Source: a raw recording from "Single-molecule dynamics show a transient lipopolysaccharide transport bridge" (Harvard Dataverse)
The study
The authors image single dye-labelled subunits (LptA, B, C, D or E) of the machine that carries lipopolysaccharide from the inner to the outer membrane of bacteria, inferred to be live Escherichia coli. Some recordings are for tracking, others for spot lifetimes.

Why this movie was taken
It is one of several recordings of labelled LptA, the periplasmic subunit, in cells with arabinose-inducible extra wild-type LptC. Here arabinose was added (concentration unknown); uninduced controls exist. Nothing is applied during filming. Yellow to white is LptA by TIRF, which lights only the cell side next to the coverslip. Blue is one inverted phase-contrast still of the cell bodies, taken about 21 s earlier and repeated in every frame, so it cannot show change and may be offset. 150 frames, 0.10 s apart, 0 to 15.2 s: the start of a 51 s recording. The field is a spot-rich 30.7 µm crop, 0.080 µm per pixel, lightly smoothed, background-subtracted, with fixed contrast and no bleach or drift correction. Spots can vanish by bleaching, blinking or leaving the lit zone; some may be dye on the glass. Brightness and spot counts are not comparable between movies.

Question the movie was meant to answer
How do single LptA molecules move when extra LptC is induced?

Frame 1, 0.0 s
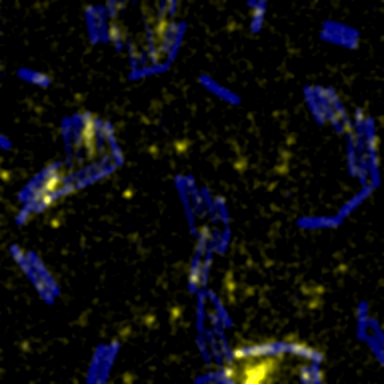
The cells are rod-shaped bacteria, inferred to be *E. coli*, lying singly, in side-by-side rafts and in end-to-end chains. From other work, the ATPase LptB drives LptFG to extract lipopolysaccharide from the inner membrane and pass it to LptC. LptC's periplasmic domain docks LptA, whose similar folds stack into a bridge to LptD/E in the outer membrane, so lipopolysaccharide can cross the aqueous periplasm. Inner-membrane proteins generally diffuse, and one linked to the outer membrane takes on outer-membrane immobility, as TolA does when a colicin bridges it [PMC5852019]. LptA in a bridge should therefore barely move, LptA only on LptC should move within the inner membrane, and free LptA should blur within a 0.1 s frame. Inducing extra LptC may offer docking sites that lead to no complete bridge, although LptC is reported to recruit LptA only within a correctly formed LptB, F, G and C complex [PMC8727689].

At this first moment LptA is unevenly detected: a few cells in the left-hand rafts hold compact bright foci or elongated streaks, while many neighbours show only faint signal. The foci could be bridged or otherwise slow LptA, and the haze could be mobile or out-of-focus molecules, but one frame cannot separate these. Many spots lie clear of any cell outline, probably dye on glass, and the intense patch beside the curved chain is too crowded to read as single molecules.

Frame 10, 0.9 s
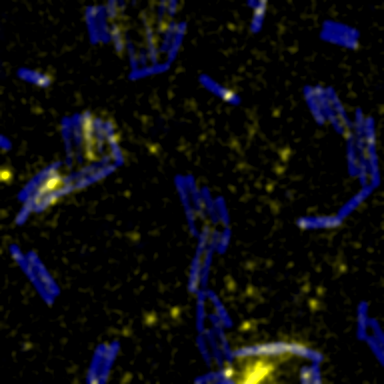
LptA shows slow or trapped behaviour in several cells, with foci that last for several frames rather than blurring at once. In the central chain, LptA near one cell's pole stays within roughly half a micrometre from the start to 0.6 s, then is gone by 0.8 s. The isolated rod in the upper part of the field has no clear focus until 0.8 s, when one appears off-centre and holds its place at 0.9 s. The brightest focus in the left raft persists throughout, while its smaller neighbour weakens.

Freely diffusing periplasmic LptA should not stay this compact, so these molecules are probably held in a bridge or on a slow membrane partner; under a second cannot distinguish those. Loss could mean unbinding, bleaching or blinking, and appearance could be capture or dye recovery. Spots clear of the cells also persist or flash for a single frame, so stillness and disappearance alone do not prove Lpt binding or release.

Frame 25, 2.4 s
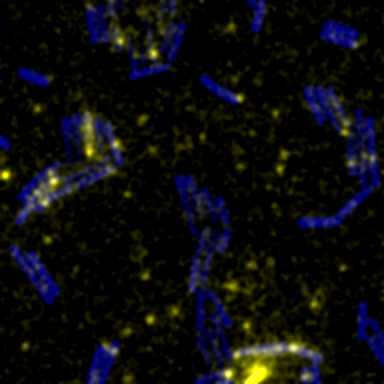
LptA now shows at least two kinds of behaviour. In the left raft, the brightest focus stays within about 0.2 µm until 1.9 s, then dims abruptly by 2.2 s, leaving a weaker spot in place. That confinement fits a bridge-held LptA, and the drop suggests that one of several dyes there bleached, blinked or left. A bright spot clear of the cells fades and recovers over the same interval, so dimming alone does not show bridge disassembly.

In the cell at that raft's edge, an LptA focus clear from 1.4 s shifts roughly half a micrometre along the cell by 2.4 s, as a slowly drifting, membrane-tethered molecule might, possibly one on LptC. The neighbouring cell keeps an elongated streak whose bright points shift, probably several LptA molecules, some mobile.

The isolated upper rod loses its focus by 1.2 s; one at its pole by 2.2 s could be the same molecule or another. The short rod at upper left loses its focus by 1.6 s.

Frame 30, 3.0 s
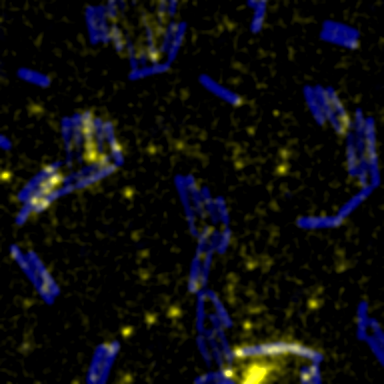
LptA keeps moving along the left raft's edge cell, the clearest slide so far. It advances about another 0.25 µm by 3.0 s, in the same direction as before, for roughly 0.9 µm since 1.5 s. A slowly moving membrane-bound LptA, perhaps on LptC, fits this better than a bridge, although a second molecule lighting up ahead of the first cannot be excluded.

Elsewhere LptA arrives, pauses and leaves the lit face within a few tenths of a second. In the central chain, an LptA focus appears near a cell's lower pole by 2.6 s, peaks at 2.8 s and fades by 3.0 s. A second emerges about 2 µm along at 2.8 s and is weak by 3.0 s. Each moves no more than about 0.3 µm, so a brief hold is more likely than free diffusion. At the end of the curved chain nearest the central chain, a bright LptA focus builds up by 2.8 s and stays put. The polar focus on the isolated upper rod dims at 2.8 s, and two foci in the right-hand raft are lost by then.

Off-cell spots also brighten and fade, so these short stays cannot be read as binding times.

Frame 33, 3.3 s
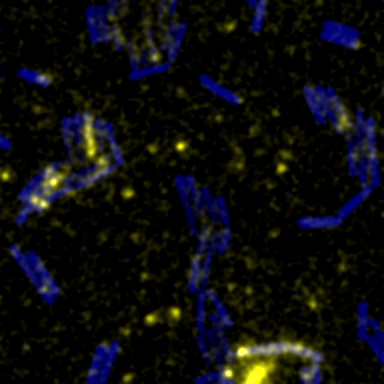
LptA in the streaked cell of the left raft looks like a mixture of held and moving molecules. A focus near the cell's lower end stays within about 0.3 µm and is compact at 3.1 and 3.2 s, while the signal above it keeps rearranging. By 3.3 s that focus is weaker and the streak more even. Slow membrane-bound LptA, some perhaps on LptC, next to a bridge-held molecule would look like this, but so would several dyes blinking in one crowded cell.

LptA on the raft's edge cell, still advancing up to 3.0 s, is gone by 3.1 s. A slow slide that stops within one frame is more likely to end by bleaching or blinking than by running out of the lit zone, though release into the periplasm would be as abrupt. The isolated upper rod's polar LptA is still present at 3.0 and 3.1 s, so its dimming at 2.8 s was not a loss; it is only faint by 3.3 s. A focus appears at one pole of the short upper-left rod at 3.3 s, too briefly to call a capture. An off-cell spot also brightens abruptly then.

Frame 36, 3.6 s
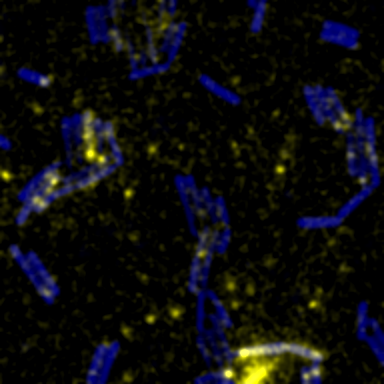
LptA in the streaked cell of the left raft is again most concentrated near the cell's lower end. The focus there, weak at 3.3 s, is compact and bright at 3.5 and 3.6 s, having moved no more than about 0.2 µm. Its return to the same place favours a molecule that stayed held, probably in a bridge or on a slow partner, while its dye or its mobile neighbours fluctuated; a second capture at that site is also possible. Just below it, near the junction with the next cell, another LptA focus sharpens at 3.4 s and holds its place to 3.6 s.

LptA at the pole of the short upper-left rod persists throughout, so its appearance at 3.3 s was more than a one-frame flash and fits a hold of at least 0.3 s. In the central chain, an LptA focus appears at 3.5 s and stays put at 3.6 s, too short to call binding. The off-cell spot that brightened at 3.3 s collapses by 3.4 s, so dye behaviour alone can produce such switching.

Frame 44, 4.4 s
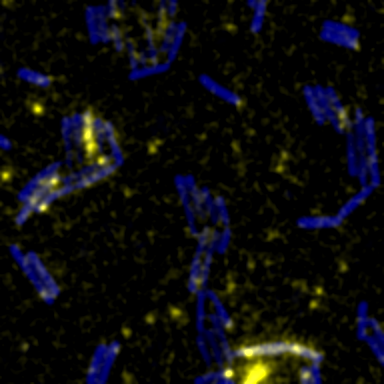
LptA is now showing its two behaviours side by side. In the lower part of the left raft, the focus that has been brightest since the start still sits within about 0.1 µm, its residual scatter no larger than that of spots stuck to the glass. After more than 4 s this is what a molecule locked in a bridge should do, though dye on the glass beneath the cell would too. In the curved chain, by contrast, the LptA focus at one end creeps along and is now about 0.6 µm from where it sat at 3.0 s, as a membrane-bound LptA might, perhaps on LptC.

In the streaked cell, a second focus sharpens by 3.9 s and stays put, while the lower-end focus shifts roughly half a micrometre toward it. That weakens the earlier reading of the lower focus as held: it is probably a slowly moving membrane-bound LptA, or several molecules exchanging brightness. The junction LptA wanders about 0.4 µm and returns, so it is confined rather than fixed.

LptA at the short upper-left rod's pole lasts until 4.3 s, about 1 s in all. The central chain's focus is lost after 3.9 s, and LptA reappears at the isolated upper rod's pole by 4.3 s. An off-cell spot also brightens at 4.4 s, so release and capture remain unproven.

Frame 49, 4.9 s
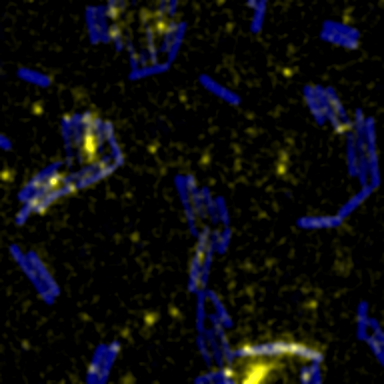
LptA in the streaked cell of the left raft gathers into one dominant focus. Its two bright points, about 1 µm apart at 4.4 s, give way to an elongated patch between them at 4.6 s, then to one bright focus from 4.7 s while the signal above it fades. Because the lower point had already been sliding toward the upper one, slow membrane-bound LptA, some perhaps on LptC, probably converged there; loss of one molecule and a shift of the other would look the same.

In the lower part of that raft, the brightest focus is still in place after a brief blurring at 4.6 s, now nearly 5 s near one point, as a bridge would be. The junction LptA dims at 4.8 and 4.9 s without leaving its site. The curved chain's creeping LptA pauses near its last position and is still lit at 4.9 s.

The isolated upper rod's polar LptA disappears by 4.7 s. In the top raft, a focus seen by 4.7 s holds to 4.9 s, possibly a capture. The central chain loses its lower-pole focus by 4.6 s; one about 2 µm away at 4.9 s cannot be linked to it. Off-cell spots beside that chain come and go as quickly.

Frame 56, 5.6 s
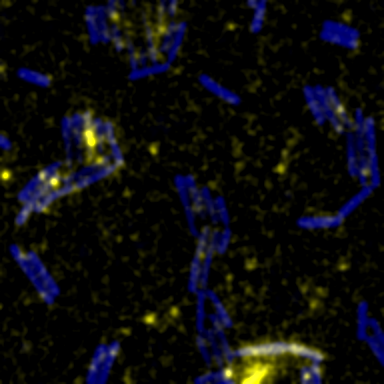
LptA in the streaked cell of the left raft now looks like at least two molecules. Its dominant focus stays within roughly 0.3 µm to 5.3 s, lengthens at 5.4 s, then resolves into two bright points about 0.5 µm apart by 5.5 s. Two slow membrane-bound LptA that had come within one spot's blur, some perhaps on LptC, would do this; a newly lit dye beside a held one would too.

In the raft's lower part, the long-held LptA stays put throughout, now more than 5 s near one point, further favouring a bridge or an equally immobile partner over LptC in a fluid membrane. A neighbouring focus peaks at 5.3 s and disperses by 5.5 s. The junction LptA brightens again from 5.0 s at its old place, so its dip was probably dye fluctuation.

The curved chain's sliding LptA goes dark at 5.0 s without leaving its line of travel, so bleaching, blinking or release could each have ended it. The central chain's LptA holds position from 4.9 to 5.5 s while its brightness fluctuates. The top raft's focus persists but is dimmer by 5.6 s. Neither change distinguishes release from dye loss.

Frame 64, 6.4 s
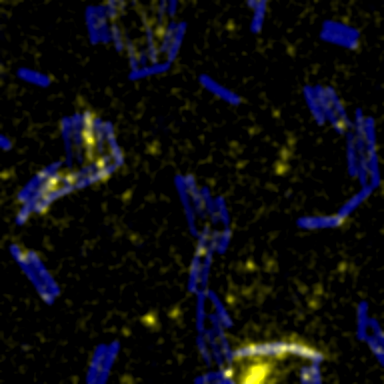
LptA in the left raft again shows long confinement beside rearranging signal. The long-held LptA in the lower part stays within about 0.1 µm until 6.4 s, when it dims. It has now been near one point for over 6 s, so an assembled bridge or an equally immobile partner is more likely than LptC drifting freely. A new focus builds up roughly 1.3 µm along from 6.1 s, either a capture or a dye lighting up.

In the streaked cell, two bright points merge at 5.7 s and spread into an even streak at 5.9 and 6.0 s. By 6.1 s a focus returns where the lower point was. One molecule may have stayed held there while others moved, though exchange or blinking also fits. The junction LptA brightens by 5.9 s and holds within about 0.3 µm.

In the central chain, the LptA present since 4.9 s stays faintly visible. In the cell above it, a second LptA slides about 0.6 µm along the cell between 5.8 and 6.2 s, then vanishes after 6.3 s. That is too mobile for a bridge and fits membrane-bound LptA, perhaps on LptC. An off-cell spot disappears just as abruptly at 6.1 s, so the loss need not be release.

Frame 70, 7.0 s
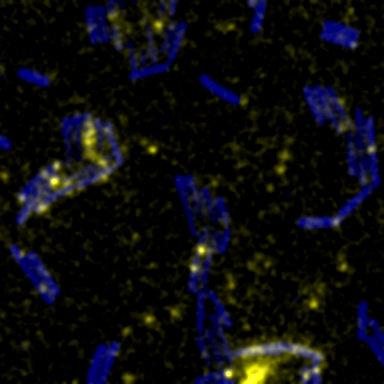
LptA in the central chain shows a long hold that is not perfectly still, with a second, newer molecule beside it. The focus visible since 4.9 s brightens and, by 6.6 s, lies about 0.3 µm from where it had been. It then stays within about 0.2 µm to 7.0 s, apart from dimming at 6.7 s. One LptA that slipped along the membrane, or a second LptA replacing it, would look alike; free diffusion fits neither. About 1.5 µm along, another LptA appears at 6.8 s and stays put; this could be a fresh capture, perhaps on LptC, or a dye recovering. A focus in the right-hand raft does the same over these frames.

In the left raft, the long-held LptA brightens again after its 6.4 s dip. At 6.8 s its signal extends toward the neighbouring focus, which is lost by 6.9 s; that molecule may have drifted closer or simply gone dark. LptA in the streaked cell spreads from a compact focus into a more even streak, as mobile or exchanging molecules would. Off-cell spots flicker similarly, so binding remains unproven.

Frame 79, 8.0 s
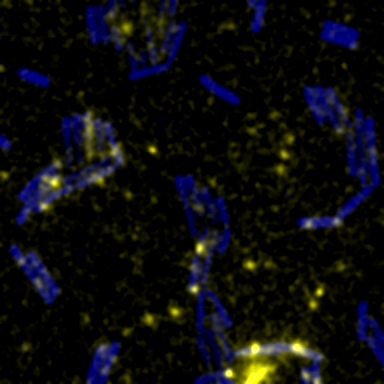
LptA in the central chain is held in a small patch rather than fixed at a point. The focus lit since 4.9 s moves about 0.25 µm between 7.8 and 8.0 s, and its scatter is about twice that of the left raft's long-held LptA. In other cells a lone inner-membrane protein, TonB, stays in patches about 0.27 µm in radius [PMC5147803], so this confinement does not by itself require a bridge. Its newer neighbour fades by 7.5 s, and LptA appears at that cell's lower pole, roughly 1.8 µm along, by 7.7 s. One molecule released and recaptured would do this, but no slide links the two.

In the left raft, the streaked cell's LptA signal falls by 7.5 s and stays low and even, through dye loss or molecules leaving the lit face. The junction LptA holds to 7.9 s, then is lost. A new focus lights near the end of the edge cell at 7.8 s, while the junction LptA is still present, so it is a different molecule. The long-held LptA remains.

The curved chain gains two LptA foci about 3.5 µm apart, each near one place from 7.5 s, possibly captures. An off-cell spot appears and persists equally well, so capture is unproven.

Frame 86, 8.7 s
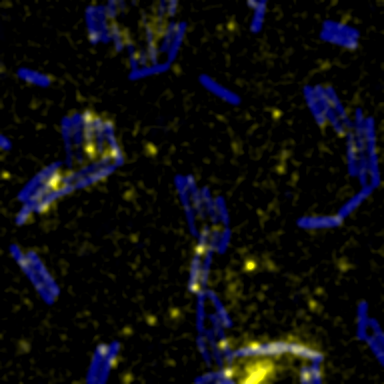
LptA in the central chain is now held at two places in the same region. The older focus, first seen at 4.9 s, stays within about 0.3 µm through 8.7 s despite dimming at 8.2 to 8.4 s. The lower-pole focus that arrived by 7.7 s also stays for about 1 s, wandering about 0.3 µm. Because both are lit together they are probably separate molecules, and because both wander, LptA tethered in a restricted patch of membrane fits at least as well as LptA in a bridge. In the cell below, LptA appears near the curved chain by 8.3 s and stays within about 0.2 µm, possibly a capture.

The left raft's edge cell shows the stiller behaviour: the focus near its end stays within about 0.1 µm from 7.8 to 8.7 s, in the cell where LptA slid past earlier. A bridge-held molecule would do this, over too short a stay to be sure. The long-held LptA remains, and the streaked cell regains a lower-end focus by 8.6 s.

The curved chain's two LptA foci give way to an even streak by 8.4 s. One returns at its old site by 8.7 s, favouring a blink over release there, though recapture fits too. A stationary off-cell spot dims and recovers likewise.

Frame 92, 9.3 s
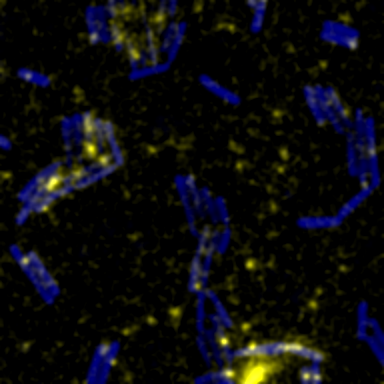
LptA in the central chain loses its longest hold while its neighbour stays. The older focus is bright to 9.0 s, weakens at 9.1 s without sliding, and is gone at 9.2 and 9.3 s, after about 4 s in one small patch. Departure from a bridge or membrane partner would do this, but so would bleaching or another blink, since this focus has already dimmed and recovered. The lower-pole LptA stays within about 0.3 µm, and the LptA in the cell below, beside the curved chain, holds to 9.3 s, so these holds end independently.

In the left raft, the edge cell's still focus goes dark at 8.9 s, again without moving first. The streaked cell's lower-end LptA has now persisted for about 0.7 s with little movement, strengthening the case for a held molecule there. The long-held LptA blurs at 9.2 s, then brightens again by 9.3 s at its site.

A stationary off-cell spot dims, brightens and dims again over the same interval, so the central loss cannot be called bridge disassembly.

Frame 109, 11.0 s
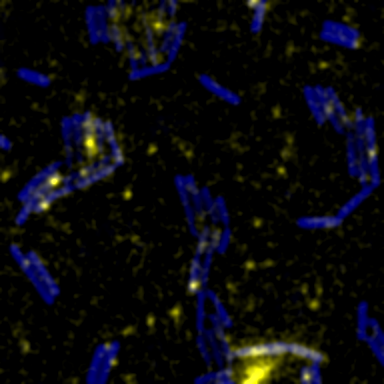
LptA in the left raft shows a moving molecule beside one that stays still. From 9.4 s a second focus separates from the long-held LptA and creeps along the cell, about 0.9 µm away at 9.9 to 10.1 s and over 1 µm by 10.4 s, before dispersing. The long-held focus does not move. One molecule may have left that site on a membrane partner such as LptC while another stayed, or a passing LptA may have lit up there.

LptA at the lower pole of the central chain also settles. It brightens by 9.6 s with a shift of about 0.3 µm, then stays within roughly 0.1 µm to 11.0 s, as still as spots stuck to glass. It wandered before, so a tethered LptA may have become locked, as in a bridge, or another LptA replaced it. LptA in the cell below weakens by 9.6 s and is gone by 10.1 s.

The streaked cell's focus weakens by 9.6 s. A fainter one follows about 0.4 µm along until 10.6 s, and a bright focus lies there at 11.0 s. Slow drift of one molecule, or exchange, fits better than one fixed docking site. A stationary off-cell spot fluctuates throughout, so persistence alone does not prove docking.

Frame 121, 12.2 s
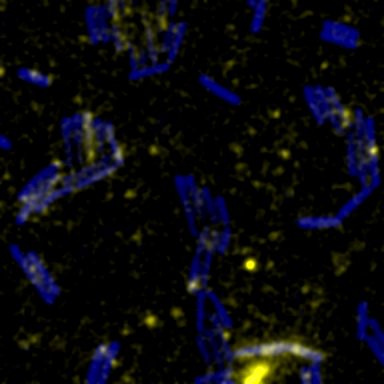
LptA in the lower part of the left raft ends its longest hold. The focus stays within about 0.2 µm to 11.8 s, weakens at 11.9 s and is replaced by faint, even signal from 12.0 s. It had marked this site since the first frame, nearly 12 s, so it is a strong candidate for LptA in an assembled bridge, perhaps more than one molecule in turn. Bridge disassembly could release it into that haze, but bleaching or a blink would look much the same. Dye stuck to glass under the cell is also possible: equally still, long-lived spots are common enough off the cells that about one should fall under a cell by chance.

LptA in the streaked cell loses its focus by 11.4 s and stays spread out, fitting mobile or exchanging molecules. The central chain's lower-pole LptA remains within about 0.1 µm, and the cell below regains a focus from 11.6 s. In the right-hand raft, LptA stays within about 0.3 µm of one place throughout. In the short upper-left rod, LptA appears near one pole by 11.5 s and lies about 0.6 µm along by 12.1 s, possibly drifting on LptC. An off-cell spot brightens sharply without moving, so brightness changes alone do not report binding.

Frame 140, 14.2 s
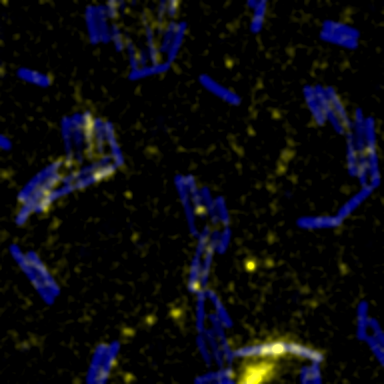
LptA in the central chain shows one site changing its behaviour and another newly occupied. The lower-pole focus stays within about 0.1 µm to 13.1 s, is nearly lost from 13.2 to 13.6 s, and is bright again from 13.7 s. It then lies up to about 0.3 µm from its former place and wanders more than twice as much. A blink alone would have returned a locked molecule to the same point, so release and rebinding on a looser partner, perhaps LptC, or the arrival of another LptA, fits at least as well. In the upper part of the chain, LptA appears by 12.9 s and wanders within about 0.4 µm to 14.2 s, a possible capture lasting over 1 s. It stays bright while the lower-pole focus is faint, so a field-wide focus shift does not explain that dimming.

The curved chain gains a bright focus by 13.6 s, while the short upper-left rod loses its LptA after 12.9 s. The right-hand raft's focus, lit since 10.7 s, is lost by 14.2 s. In the left raft's lower cells, elongated patches form by 14.2 s, probably mobile or crowded LptA.

An off-cell spot also dims at 13.6 s and recovers, so rebinding is unproven.

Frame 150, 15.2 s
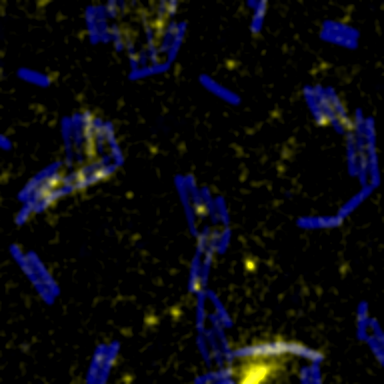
LptA in the central chain remains at both sites. The upper focus, which wandered earlier, now stays within about 0.1 µm despite dimming at 14.7 s, extending its hold beyond 2 s. The lower-pole focus keeps wandering by about 0.2 µm and is weaker by 15.2 s. The upper one has come to behave more like bridged LptA, while the lower one still fits LptA tethered in a small patch of membrane.

Elsewhere holds are shorter. The curved chain's focus, present since 13.6 s, fades at 14.9 s without sliding, leaving an even streak by 15.0 s. In the left raft's lower cells, the patches resolve into foci: one stays put from 14.3 to 15.0 s and then fades, another nearer the junction with the upper cells holds from 14.2 to 15.2 s. By 15.2 s a third brightens at the raft's old long-held site, more likely another molecule than one that moved. LptA appears in the top raft by 14.9 s and in the right-hand raft from 14.4 s, perhaps captures.

A stationary off-cell spot dims and recovers twice. LptA is therefore mixed, held and mobile, but this recording alone cannot assign that mixture to extra LptC.

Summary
LptA is thought to form the periplasmic part of a protein bridge that carries lipopolysaccharide from LptB, F, G and C in the inner membrane to LptD/E in the outer membrane. A bridged LptA should barely move, one on LptC alone should move with the inner membrane, and a free one should blur. Over 15.2 s LptA showed all grades of motion between fixed and blurred. In the lower left raft, one site held LptA from the first frame to 11.8 s. The central chain held LptA in one small patch from 4.9 to 9.1 s, and at its lower pole from 7.7 s to the end, with a near-loss at 13.2 to 13.6 s. A third hold began in that chain by 12.9 s. Other foci slid: about 0.9 µm in the left raft's edge cell (1.5 to 3.0 s), about 0.7 µm in the curved chain (3.0 to 4.9 s), and about 0.6 µm in the central chain (5.8 to 6.2 s). In the left raft's streaked cell, LptA kept rearranging. Several slides ended by the focus going dark rather than by its leaving the cell.

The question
The movie answers partly. With LptC induced, LptA falls into three kinds. A few foci are as still as dye on glass, scattering about 0.04 µm: the left raft's long hold, and the central lower pole from 9.7 to 13.1 s. Others wander in patches of about 0.2 µm radius for seconds, as the central chain does at 6.3 to 9.0 s and 13.7 to 15.2 s. Lone membrane proteins do that too: TonB keeps to patches about 0.27 µm in radius and FepA to 0.18 µm [PMC5147803], so confinement alone is not a bridge. Others slide, and may be LptA on LptC. LptC is not labelled, so the partner is inferred. About one still spot under a cell is expected from dye on glass, and off-cell spots flicker, so no hold time is a bridge lifetime.

Tracked the same way, still LptA makes up about 7 to 19% of cell tracks lasting 0.8 s or more in this and three other induced recordings (7 of 36 here), against 14 of 23 and 7 of 19 in two uninduced ones. That is the direction expected if extra LptC draws LptA onto mobile partners and away from bridges. It is suggestive only: there are two uninduced movies, they are more sparsely labelled, and crowding can inflate apparent motion.

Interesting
1. LptA can change from wandering to still and back at one place. The central lower pole wanders from 7.7 to 9.5 s, is still from 9.7 to 13.1 s, then wanders again from 13.7 s, about 0.2 µm away. A bridge may have assembled on a tethered LptA and come apart, or molecules may have replaced each other. Confidence is low. Two-colour tracking of LptA and LptC, or LptA and LptD, with dye blinking measured on fixed cells, would test it.

2. Neighbouring cells differ greatly: the curved chain carries LptA signal along its length throughout, with brighter foci that come, slide and go on top of it, while the isolated upper rod is mostly dark. The difference is moderately certain; its cause is not. LptA amount, dye entry or contact with the glass could explain it. Total LptA per cell could be measured with a second, fluorescent-protein tag.

3. Several holds lie near cell poles (3.3 to 4.3 s in the short upper-left rod; 7.7 to 15.2 s in the central chain). Less mobile polar envelope might retain LptA, but the sample is small and the outlines may be offset. Confidence is low. Mapping many tracks onto simultaneously imaged membranes would test it.

